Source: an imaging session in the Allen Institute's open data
# Drinking quiets upper motor cortex far more than dry licking does

A thirsty mouse was learning to draw a water spout towards her mouth with the activity of one neuron in motor cortex. Sometimes she could not wait. With the spout still a little short of its goal, she reached it with her tongue and licked it while it was dry. These mistakes made an experiment that nobody had planned, because they separated licking from drinking.

The neurons around the chosen cell treated the two very differently. Both kinds of licking began with a similar volley of activity. When water came, the volley collapsed and activity fell across the imaged patch. When the spout was dry, the cells kept firing. A few other cells, three of them close neighbours, were more active at the end of a drink than at the end of a dry bout.

The session holds two more surprises. The mouse's success fell sharply although the chosen neuron kept firing. And stimulating single spots with light suppressed the surrounding cells while exciting a few cells hundreds of micrometres away.

## The circuit and the experiment

The cells lie 155 µm deep in primary motor cortex, near the top of layer 2/3. Pyramidal neurons in this layer are known to combine sensory and thalamic input, to excite one another and local inhibitory cells, and to drive the deeper neurons that carry commands out of cortex. The mouse, a four-month-old female, made the calcium indicator jGCaMP8s under a promoter that favours excitatory neurons. A virus added the light-gated channel ChRmine, in a form designed to stay near the cell body.

This account rests on 94 cell bodies with clear activity, imaged 58 times a second. Responses are given as percentages of baseline fluorescence. A "transient" is a brief calcium rise well above the noise, probably a burst of spikes. The "neuropil" is the mesh of axons and dendrites between cell bodies, whose glow pools the activity of many neurons.

This was the mouse's third session of the task. After a tone, fluorescence above a threshold in one "conditioned neuron" moved the spout forward in steps. Thirteen steps within ten seconds brought it to where a lick released water. She succeeded on 62 of 109 trials in 19 minutes. Mice typically improve at this task within tens of trials, through changes in rather few cells (Daie and colleagues, 2026, bioRxiv preprint). Rest periods flanked the task, and before and after these a laser stimulated 50 chosen spots one at a time.

## Drinking turns the circuit down

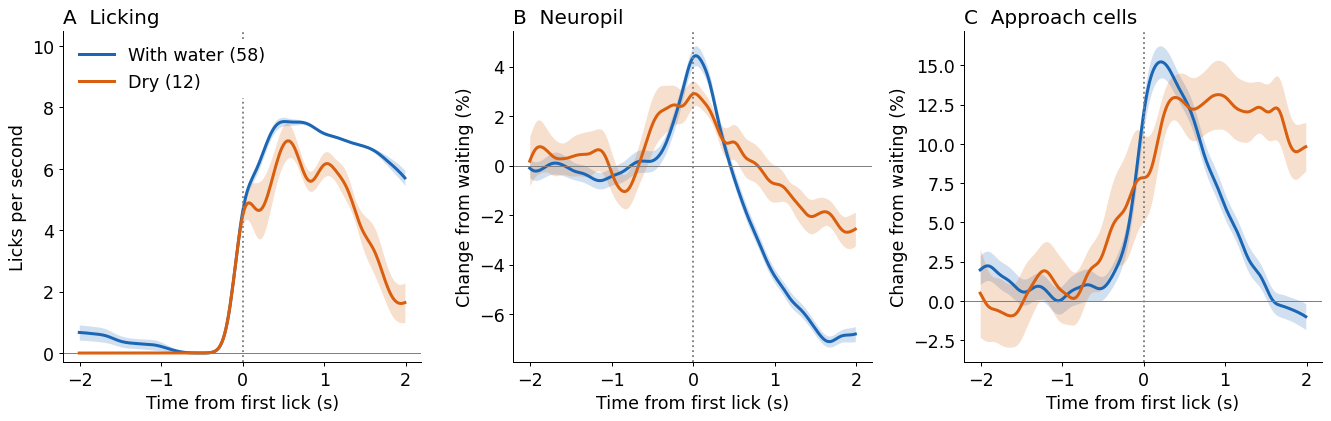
After every one of the 62 rewards, the neuropil fell below its level while the mouse was waiting for the spout. The average trough was 6.7% deep and came about 1.7 seconds after the water. During drinking, 44 of the 94 cells were reliably suppressed and six were excited. The mean rate of transients dropped from 5.1 to 3.3 per cell per minute.

The mouse also made 20 dry bouts of licking, usually with the spout one to three steps short. Twelve lasted long enough to compare with drinking. From half a second to a second and a half into the bout, she licked 7.1 times a second with water and 5.7 times without. Over the same interval the neuropil fell 4.0% with water and only 0.6% without. Transients became rarer during drinking, but not during dry licking. Six trials contained a long dry bout and then a rewarded one, and in all six the rewarded bout was the quieter.

The cells that fired as the spout arrived and licking began, called approach cells here, showed the difference best (panel C). Around the first lick they rose by about 11% in both kinds of bout. A little over a second later they were back to 3% above their waiting level if water had come, and 12% above it if none had.

Movement of the brain is an unlikely explanation. Small structures that brighten or dim with focus showed no shift during drinking, and more licks did not deepen the dip. Changing blood volume could darken the image, but would not easily remove discrete transients. Stray neuropil light does contribute to the cells' dip, yet with a stricter allowance for it, 32 cells were still suppressed and ten excited.

One reading is that these cells follow the effort to get water, and lose their drive once the brainstem's licking rhythm can do the rest. There is a parallel in mice handling food, whose motor cortex is active during manipulation and quietens during chewing (Barrett and colleagues, 2026, bioRxiv preprint). However, a dry spout was also a more distant spout. The cells might be following a longer reach of the tongue, or body movements that stop during drinking, and not the water itself.

## A loosely ordered volley accompanies the first licks

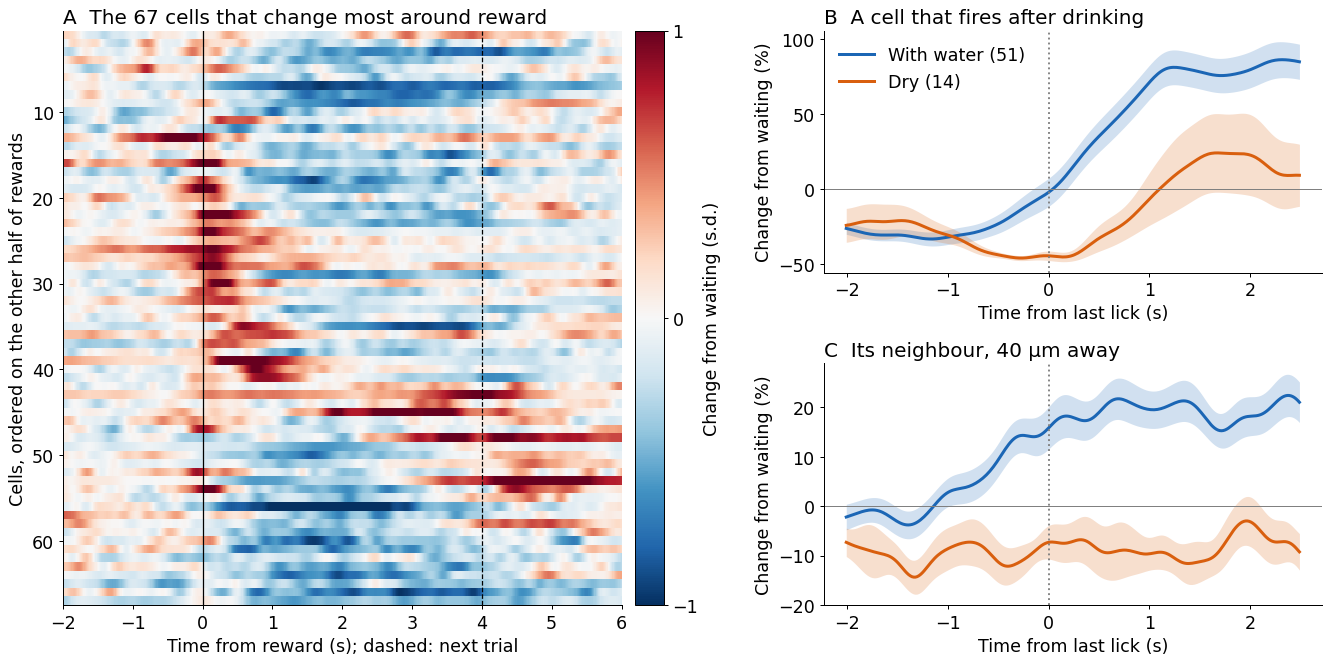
In all, 67 cells changed their activity around reward (panel A). Thirty were excited in the second surrounding it. The conditioned neuron peaked first, 0.27 seconds before the water, as expected of the cell that moves the spout. The 29 approach cells began to rise as the spout closed in, but most peaked just after the lick that released the water. Twenty-four peaked between about 0.15 seconds before reward and 0.3 seconds after it, and five peaked 0.5 to 0.9 seconds after it.

The order was loose. Peak times on alternate rewards had a rank correlation of about 0.4, and without the five latest cells no order was reliable. Membership also varied. The typical approach cell produced a detectable transient on only 19% of rewards, so each arrival recruited about seven of the 29.

It would be tempting to think that the conditioned neuron ignites the others. At rest, however, its transients were followed by no measurable rise in the approach cells (0.6%, with a standard error of 0.8%). In the task, a quick run of spout steps raised them by 4% when the mouse did not lick and by 11% when she did. The link from the conditioned neuron to this group therefore probably runs through the outside world. The neuron moves the spout, the mouse senses it and starts to lick, and that sensory and motor activity reaches the approach cells.

## A few cells mark the end of a drink

Thirteen cells were excited three to five seconds after reward, as licking ended and the next trial began. Four of them clearly distinguished a finished drink from a finished dry bout, which typically lasted half as long. In the two seconds after the last lick, the strongest stood 56% above its waiting level following water, and 8% below it following a dry bout (panel B above). This cell was suppressed during both kinds of licking and rebounded after both, but sooner and higher after water. Its neighbour stood 19% above and 8% below (panel C). The start of a trial was not the trigger, because neither cell was raised when a trial began after a failure. Two other late cells were at least as active after dry bouts, so this late activity is not all about reward.

These two cells and a weaker third lay within 62 µm of one another, in a field about a millimetre wide. Four cells drawn at random form so tight a trio a few times in a thousand. The cluster was noticed after the fact, though, and the thirteen late cells as a whole were not clustered.

All three neighbours happened to be stimulation targets. Each responded strongly to its own pulse, and none reliably excited either of the others. At rest their activity was uncorrelated. They are thus separate cells that may share an input, with no sign that they sustain one another. That input might report swallowing, a return to resting posture, or the outcome of the trial.

Daie and colleagues found that changes in connectivity during learning are concentrated in cells active before trials begin, and these late cells may be of that kind. Here their combined activity did not predict how quickly the next trial was completed (correlation near zero over 62 trials).

## Firing is sparse, and cells keep their roles

The median cell produced 3.0 transients a minute during the task, and the middle 80% of cells ranged from 1.4 to 12.4. The busiest fifth supplied 54% of all transients. A typical transient raised fluorescence by 75% and stayed above half its peak for a little over 0.4 seconds. One in a hundred exceeded 250%. The intervals between transients were about as irregular as those of a random process. Silent cells and most single spikes escape this count, so it describes bursts in the more active neurons.

The task did not raise overall activity. The median rate at rest was 3.5 a minute, not reliably different, and cells busy at rest tended to be busy in the task (rank correlation 0.69). The task mainly changed when they fired.

That timing held through the session. Among the 67 modulated cells, the response profile around the first 31 rewards matched the profile around the last 31 with a median correlation of 0.54. Random halves of the rewards gave 0.58, so noise accounts for nearly all the mismatch. Only four of the 94 cells changed clearly, the conditioned neuron among them. A plausible basis is that each cell's excitability and inputs set its rate and its place in the trial, and that neither changes much in 19 minutes.

## Success fell, but the conditioned neuron kept firing

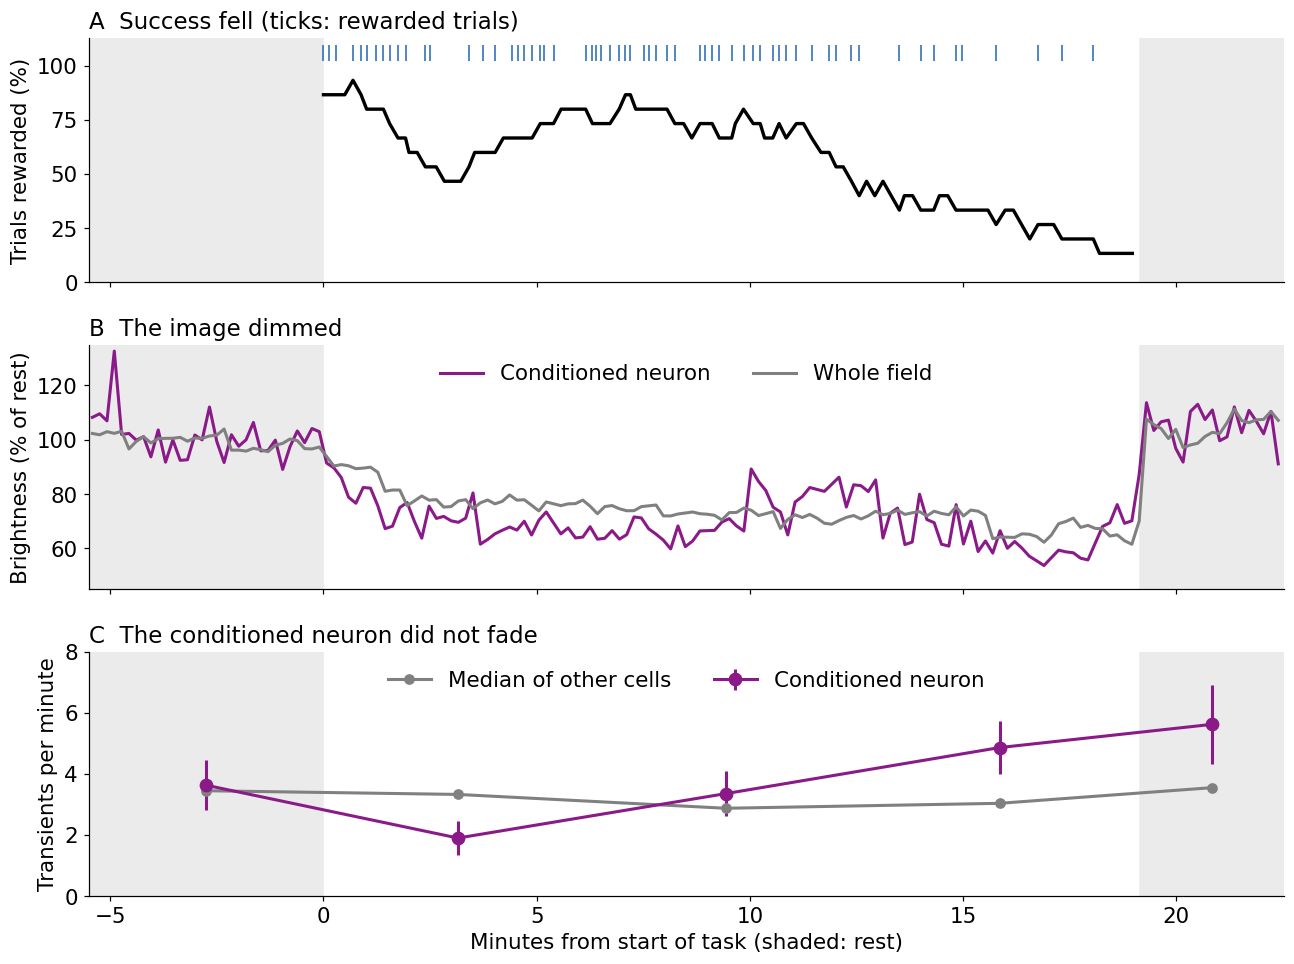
The mouse won 67% of trials in the first third of the task, 76% in the second and 28% in the last. She had not obviously lost interest, since on late successes she still collected the water a median of 0.08 seconds after it became available. Nor had the neuron tired. Its detectable transients rose from 1.9 to 3.4 to 4.9 a minute across the thirds, while the median of the other cells stayed near three.

The image, meanwhile, had dimmed. By the last third the field had lost 31% of its resting brightness and the conditioned neuron 36%. Brightness returned in full after a short break, which points to drift in the microscope and not bleaching. The experimenter noted the drift and adjusted the threshold once, at an unrecorded time, which may be why success held up in mid-session.

The interface reads absolute brightness, so dimming makes the task harder. Yet most of the dimming came in the first three minutes, long before the lasting fall in success. The focus then shifted near the tenth minute, and from that point the same measured brightness moved the spout only about half as often. A drifting interface is thus the probable cause of the failures, but dimming alone does not explain their timing.

Early on, small fluctuations were enough to move the spout, and only 16% of its steps followed a clear transient. Steps without a clear transient later fell from about 1.4 a second to 0.4. By the last third, 52% of steps followed a clear transient. Most early rewards were thus earned by small signals, perhaps single spikes mixed with noise and neuropil light, and most late rewards needed a real burst.

This can imitate learning. The conditioned neuron's signal in the second before the spout arrived grew from 20% to 39%, the most consistent upward trend of any cell. But when only large bursts can win, the winning trials must contain large bursts. Over all trials, its mean activity showed no reliable trend, and it had no reliable response to the tone.

Its rising rate of transients is better evidence, and ranked fifth among 79 sufficiently active cells. Even so, the final rate was not reliably above its resting rate of 3.6 a minute, and the rise coincided with the shift of focus, which made the cell easier to see. The neuron may have been starting to learn, but this session cannot establish it.

## A stimulated spot suppresses its surroundings

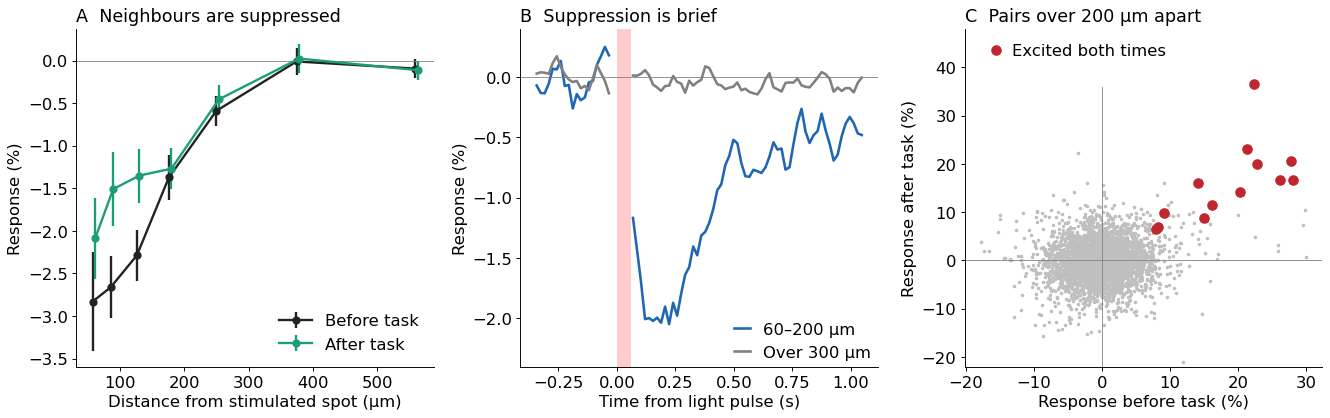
Each light pulse lasted 62 milliseconds, and each spot had about 20 usable repeats before the task and 20 after. Of 47 measurable targets, 43 responded in each block, with median responses of 76% and 68%. Strong responders stayed strong (rank correlation 0.93). Cells 10 to 30 µm from the spot were reliably excited in half or more of cases, probably by the light itself, so a pulse often drove a small group.

Farther out the sign reversed. Cells 60 to 200 µm away dimmed by 2.0% before the task and 1.5% after it. The effect was small but nearly universal: the average was negative around 46 of the 50 spots, and in 83 of the 94 cells. It was deepest about 0.2 seconds after the pulse began, had half recovered by 0.43 seconds, and was absent beyond 300 µm. It remained without any correction for neuropil light. Cells lost about twice as much signal when they had just been active as when they had been quiet, as expected if the pulse interrupts ongoing firing.

The probable mechanism is that the driven pyramidal cells recruit inhibitory interneurons, whose dense local axons restrain many neighbours. Similar suppressive surrounds are known in auditory and parietal cortex (Khoury, Ferrone and Runyan, 2025, Journal of Neuroscience). In this patch of motor cortex, inhibition outweighed excitation from about 45 µm outwards.

The weaker suppression after the task should not be credited to learning. The difference was not reliable across spots, and suppression had already slipped from 2.0% to 1.7% between the halves of the first block. The conditioned neuron's own response to light did not change reliably (131% before, 159% after), nor did its average effect on other cells.

## A few distant cells are strongly excited

Beyond the suppressed zone the average response was near zero, but this concealed rare, strong effects (panel C above). Among 3,597 pairings of a spot and a cell more than 200 µm apart, 13 showed clear excitation both before and after the task. Chance would give between one and two. They involved nine cells, 250 to 600 µm from the spot, and the responses averaged 18% before and 16% after. At most three distant pairs were suppressed with the same reliability. Strong excitation was similarly rare closer in, appearing in two of about 1,000 pairs at 45 to 200 µm.

The effect also held as a prediction. Of 33 distant pairs picked on the first block alone, 29 were positive again in the second, although at about half the size.

Layer 2/3 pyramidal cells are known to send long horizontal axons. One guess is that these carry a few unusually strong connections. A single cortical synapse rarely makes a cell fire, however, and there is a rival: the light may have struck the distant cell's own axon and fired it backwards, which confining the channel to the cell body reduces but does not rule out. A stray beam of light seems less likely, since the neuropil around these cells rose by about 1% at most, against 15% at a real target. The pairs are specific and last across the 40 minutes between blocks, but they are not proven synapses.

## How far this goes

These are measurements from one dim imaging plane in one mouse. Licks were the only movements available, so posture, forelimb movement and arousal could contribute to any of the task responses. Times allow for a 0.3-second offset between the imaging and behavioural clocks. Distances assume a field one millimetre wide, which gives cell bodies their normal size; the recorded calibration would double them. The firmest results are the quieting during drinking and the suppressive surround. The contrast with dry licking rests on a dozen or so bouts. Occasionally withholding water with the spout at its usual place would show whether these cells respond to the water or to the end of the reach.

